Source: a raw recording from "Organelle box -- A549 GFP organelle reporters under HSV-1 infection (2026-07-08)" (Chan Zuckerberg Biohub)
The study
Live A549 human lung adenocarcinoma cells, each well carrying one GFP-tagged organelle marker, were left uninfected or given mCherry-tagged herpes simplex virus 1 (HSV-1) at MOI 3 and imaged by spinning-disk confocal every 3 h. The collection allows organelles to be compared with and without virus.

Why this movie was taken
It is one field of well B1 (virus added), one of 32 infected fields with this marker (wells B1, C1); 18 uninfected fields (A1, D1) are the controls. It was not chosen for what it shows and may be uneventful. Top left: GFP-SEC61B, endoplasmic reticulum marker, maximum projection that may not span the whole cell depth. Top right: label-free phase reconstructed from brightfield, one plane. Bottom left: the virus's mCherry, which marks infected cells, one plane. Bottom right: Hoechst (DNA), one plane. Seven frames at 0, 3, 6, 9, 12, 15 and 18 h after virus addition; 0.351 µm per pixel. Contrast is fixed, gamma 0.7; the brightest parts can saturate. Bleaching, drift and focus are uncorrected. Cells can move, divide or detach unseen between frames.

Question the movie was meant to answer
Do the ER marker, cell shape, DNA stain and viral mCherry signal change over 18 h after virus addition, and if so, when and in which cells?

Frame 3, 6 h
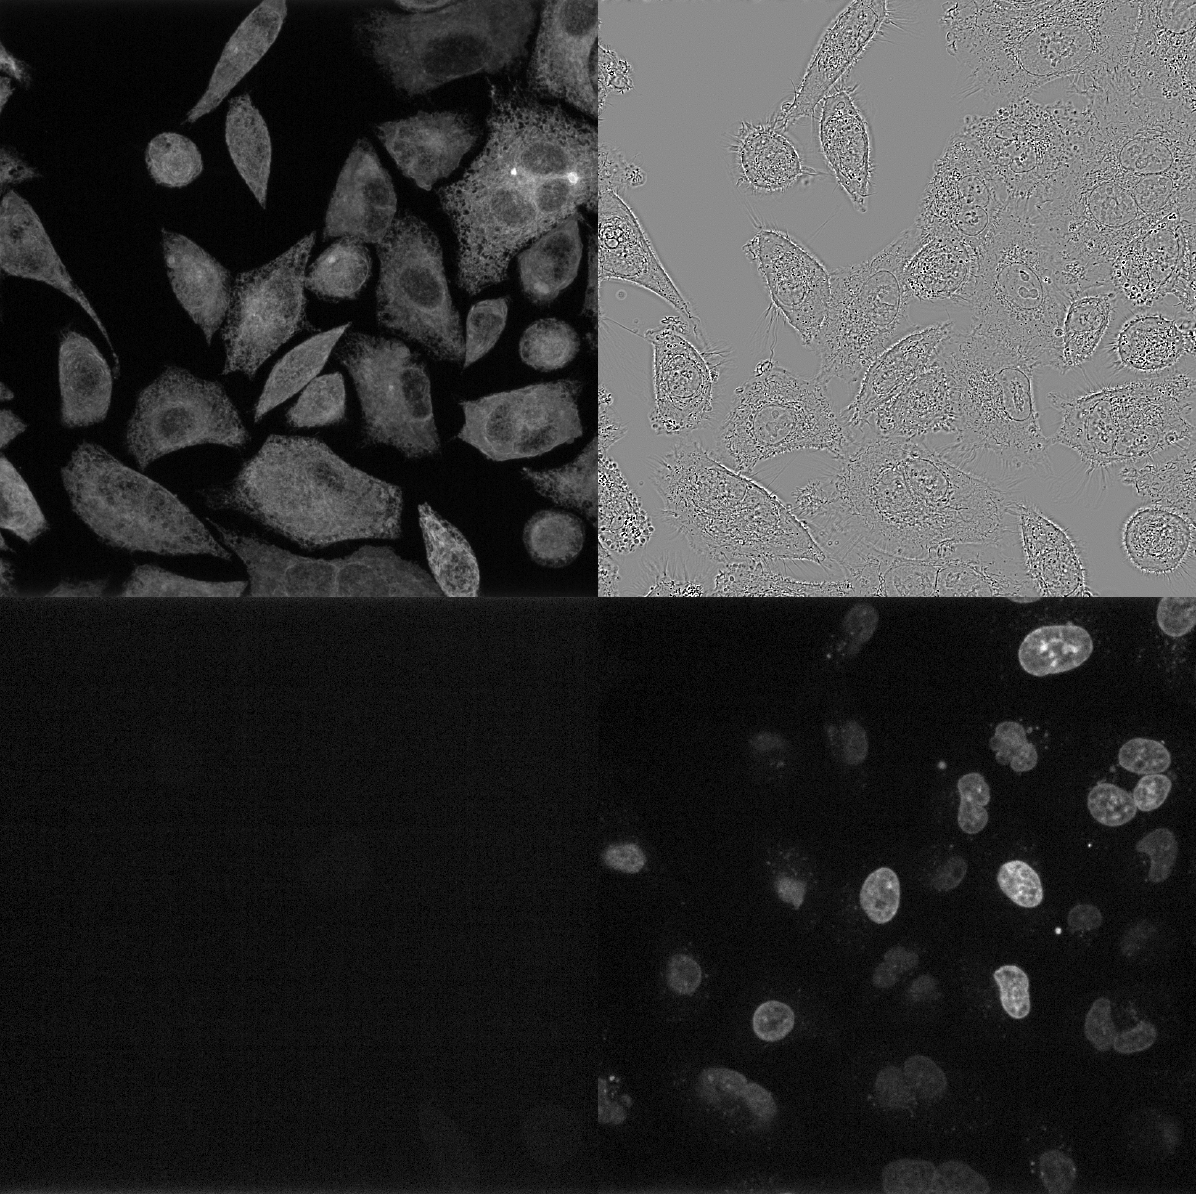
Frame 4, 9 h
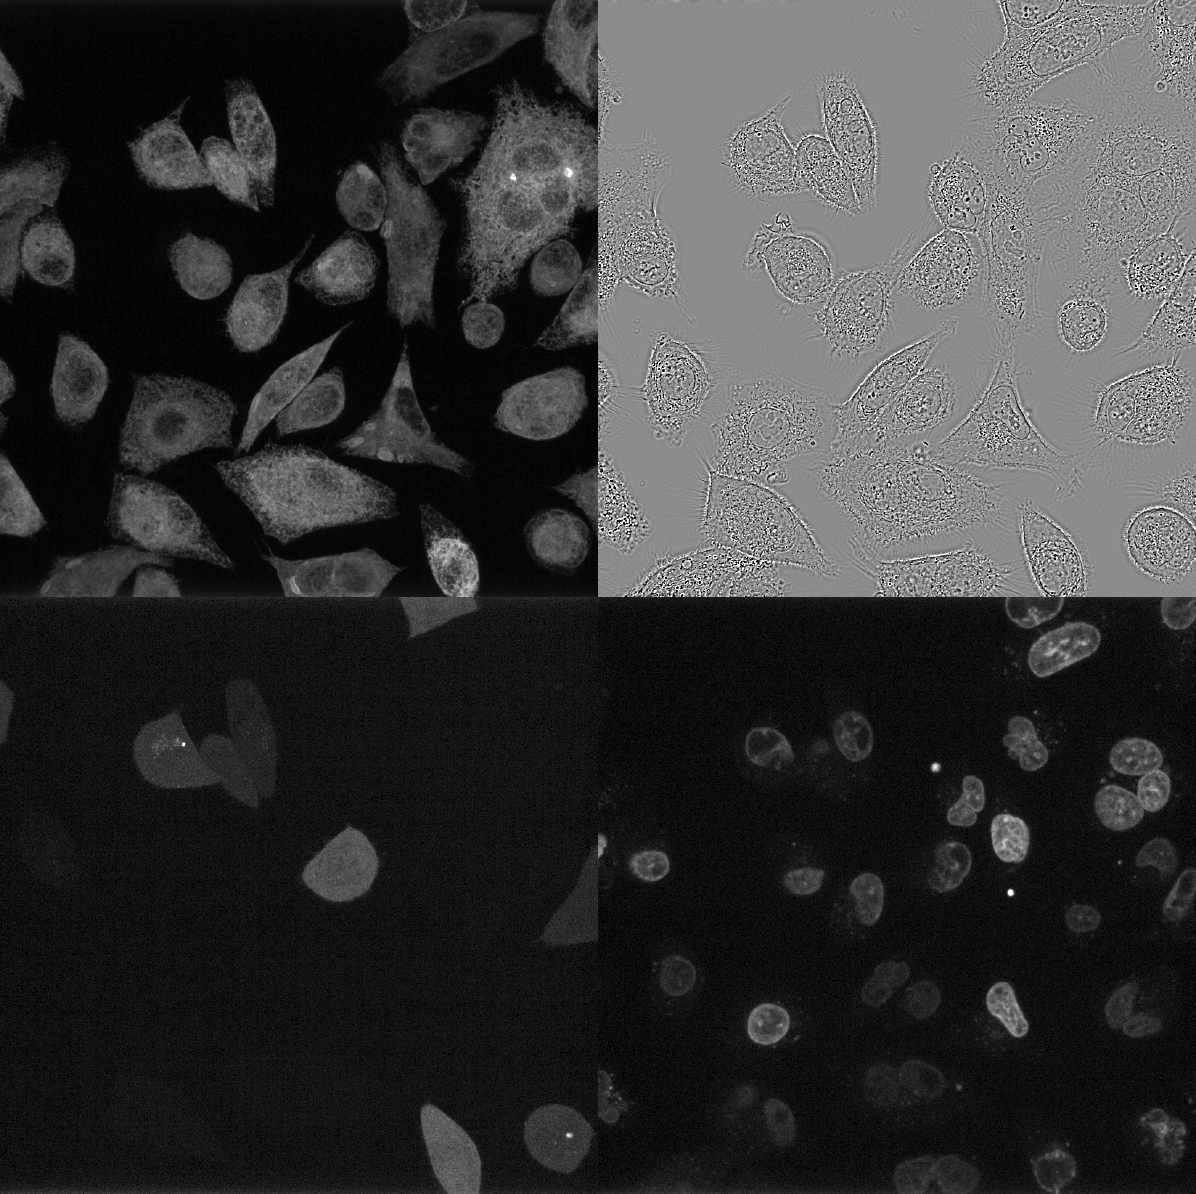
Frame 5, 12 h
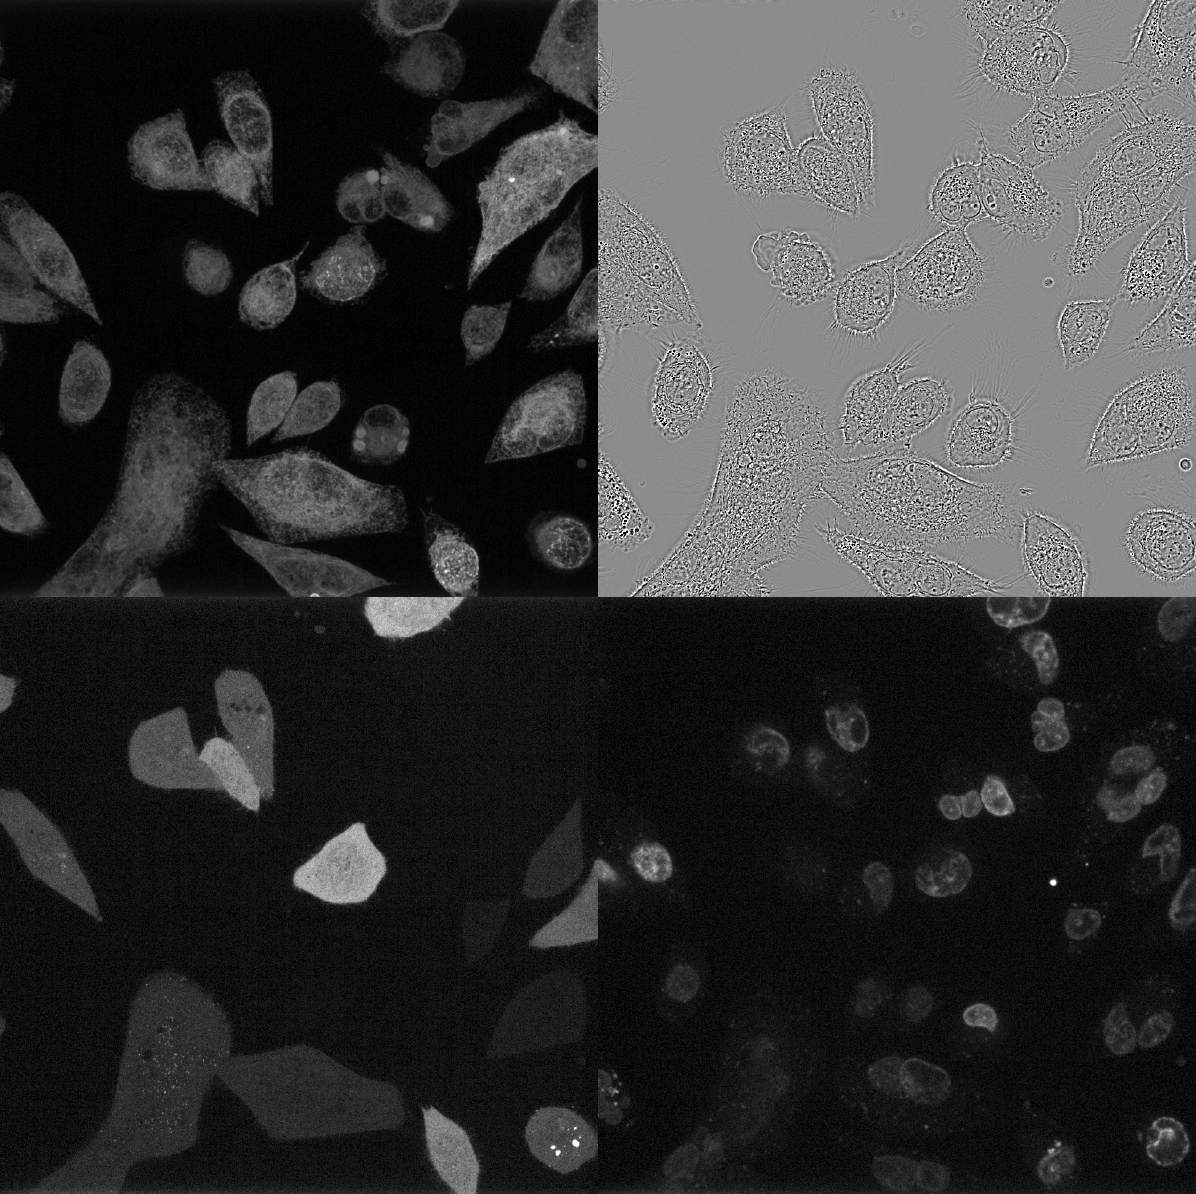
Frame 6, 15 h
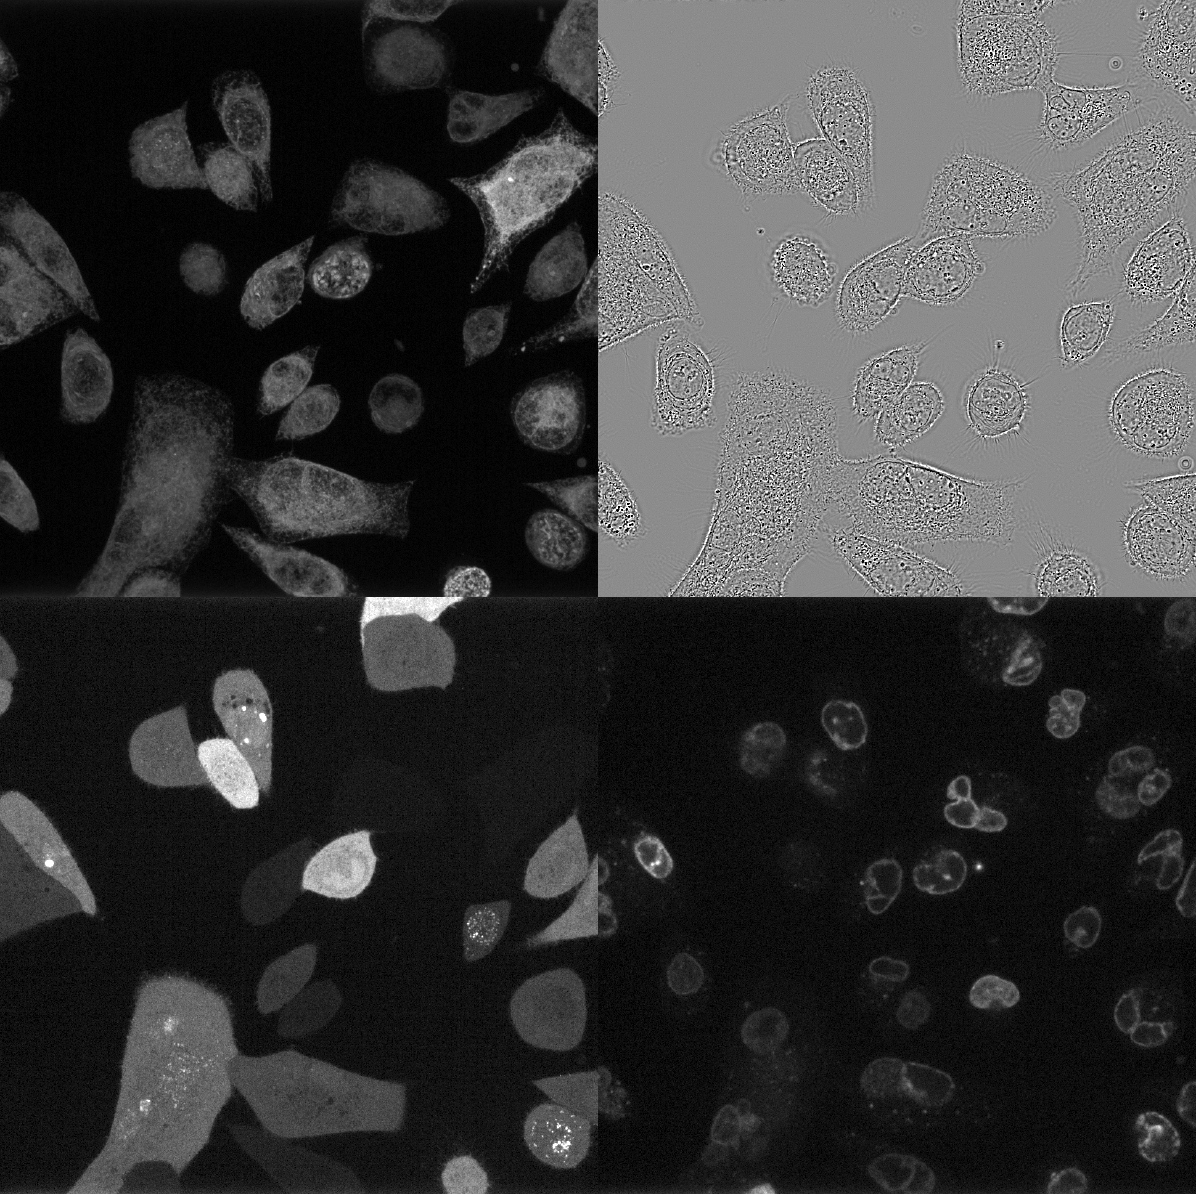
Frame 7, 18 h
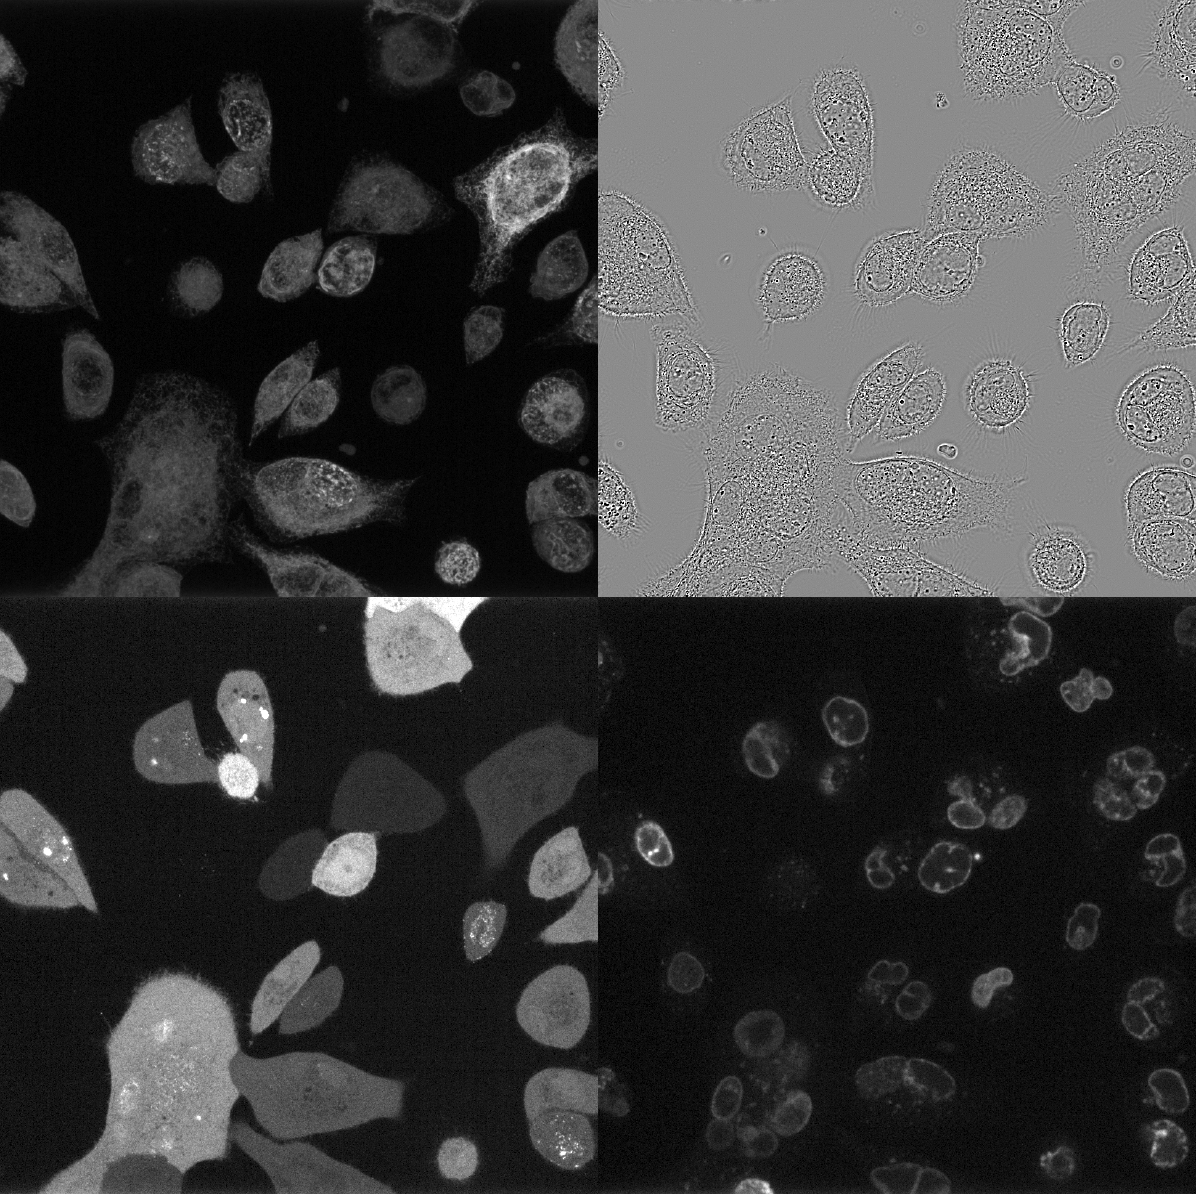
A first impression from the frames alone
ER clumps over only one of two nuclei sharing a cytoplasm. At 18 h SEC61B forms bright coarse clumps over one nucleus, while the ER over the other nucleus stays smooth. The earlier note matched the clumped side to the nucleus with the chromatin rim and the spared side to textured chromatin. Diffusible cytoplasmic factors should reach both nuclei, so ER or nuclear-envelope remodelling may be controlled locally by the state of the nearby nucleus, for example by capsid egress or by infection of only one nucleus. This is inference from one cell, one time point and a projection. It matters because the second nucleus is an internal control for whole-cell stress.

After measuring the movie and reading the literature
ER clumps start over one of two nuclei
In 2 of 15 nucleus pairs examined in virus-infected cells, the endoplasmic reticulum marker turned clumpy over one nucleus before or without the other in the same cell, but a match to that nucleus's DNA pattern was measured in only one of the two.

First, what failed or could not be run. The chromatin link does not repeat: in the one other cell with staggered ER clumping, the first-clumped nucleus has no resolved rim lead at 12 h and a weaker rim at 15 and 18 h. Across pairs, rim and clumps fall on the same side in 9 of 15 by hand and 10 of 21 and 11 of 16 automatically, near chance. Z-stacks and replication, lamin or capsid stains are not available, so cause is untested.

What is seen is still clear. In infected A549 cells the ER marker SEC61B breaks into bright clumps over nuclei, in 21 of 111 nuclei at 18 h against 0 of 63 uninfected. Over all frames it is 49 of 801 against 1 of 383 nucleus-frames. These come from four infected fields in two wells and two control fields, so nuclei are not independent.

In the flagged cell two touching nuclei share a cytoplasm that fills evenly with viral mCherry. At 18 h, 186 of 205 clump pixels lie in one nuclear outline and none in the other. The difference is present at 15 h and survives moving the measuring discs (ratio 1.46 at 15 h, 2.09 at 18 h). In this cell the clumped nucleus already had the stronger DNA rim at 12 h (1.48 [1.17-1.82]), so the first reader's match holds for it.

A second cell, in field_B_1_6 of the same well, starts clumps over one nucleus at 15 h and has them over both at 18 h. Thus 2 of 15 infected pairs show staggered clumping. Most others are both smooth or both clumped. This favours timing over lasting protection, but with two cells it could be ordinary stagger, local ER folding or nuclear depth.

One population result supports a link between chromatin and later ER change: of 58 tracked nuclei unclumped at 15 h, the seven that clumped by 18 h mostly had strong rims beforehand (p 0.045, uncorrected). Many strongly rimmed nuclei never clump here (25 of 39), so a rim is not sufficient.

The maximum projection could misplace clumps above, on or inside the nucleus and may miss part of the depth; single-plane Hoechst could hide a rim in the left nucleus; three-hour sampling limits ordering. None would readily create clumps bounded by one nuclear outline.

The record has no paper. The nearest opened paper, PMC6406291, shows VAPB rising at the envelope with calnexin unchanged. I found no account of staggered ER clumping between two nuclei in ten searches of open papers. A survey of all 32 infected fields with the archived 3D stacks would decide it.

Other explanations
1. Local ER folding, cell rounding or different nuclear depth, chromatin match coincidental (35%). For: chromatin match fails in the second cell; projection may not span the cell; Hoechst is one plane. Against: clumps fit one outline; fine ER remains visible over the left nucleus.
2. Two overlapping cells (5%). For: no z-stack. Against: identical mCherry rise, no border, paired since 0 h.
3. Only one nucleus infected (5%). For: left stays textured to 18 h. Against: nothing in this data identifies infection per nucleus; mCherry fills both.
4. Chance stagger of a whole-cell process (5%): both nuclei would clump, one just crosses first. For: most infected pairs are both smooth or both clumped. Against: the 18 h target difference is about two-fold and the left has no clump pixel.
5. Bleed-through, saturation or frame error: rejected.

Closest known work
Nearest: PMC6406291 (opened, passages): in HSV-1-infected HeLa cells VAPB, an ER protein, rises at the nuclear envelope while the calnexin NE:ER ratio does not change. Same: ER protein at the nucleus in infection. Differs: fixed cells, no clumps, no paired nuclei. Left as new: SEC61B clumps starting over one of two nuclei in a shared cytoplasm.
PMC5378911 (opened): chromatin pushed to the edge in HSV-1 nuclei; covers the DNA rim, no ER or binucleate match.
PMC13757682 (opened): review of HSV-1 nuclear remodelling; passages read have no per-nucleus ER comparison.
PMC12548478 (opened): KSHV expands nucleoplasmic reticulum; possible structural parallel, other virus.
PMC6080407 (opened): EM continuity of perinuclear space, ER and Golgi.
PMC7948757 (opened) and PMC9431706 (opened): searched words gave no ER-clump or binucleate result.
PMC6681629, PMC6584977, PMC8412291: abstracts only; nuclear membrane proliferation or deformation with Us3/pUL21.

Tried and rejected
My first draft said the field_B_1_6 cell repeated "rim first, then clumps". By eye the upper nucleus looks rimmed earlier at 12 h, but measurement does not resolve it and reverses later: withdrawn.
Rim and clump on the same side as a general rule: not found (9/15, 10/21, 11/16; uninfected automatic pairs 4/7 and 8/13).
Clump ratio as a discriminator: weak (uninfected automatic maximum 2.12).
Inside-versus-ring contrast: a first version gave 0.92 in clumped nuclei, against nuclear confinement, but its ring included cell edges and background. Restricted to the cell interior it is 1.81, above 1 in 11 of 13 measurable nuclei; 2 of 13 are not.
Two nuclei: field_C_1_8 (x 305, y 110) has clumps across both regions and is not a repeat. mCherry over the clumped nucleus is not higher (208 vs 211).
False positive: one uninfected nucleus-frame exceeded 0.25 at 9 h; three infected ones did at 3-6 h, before mCherry was clear.
Not runnable: z-stacks, ICP8, lamin, capsid stains, the other 28 infected fields.

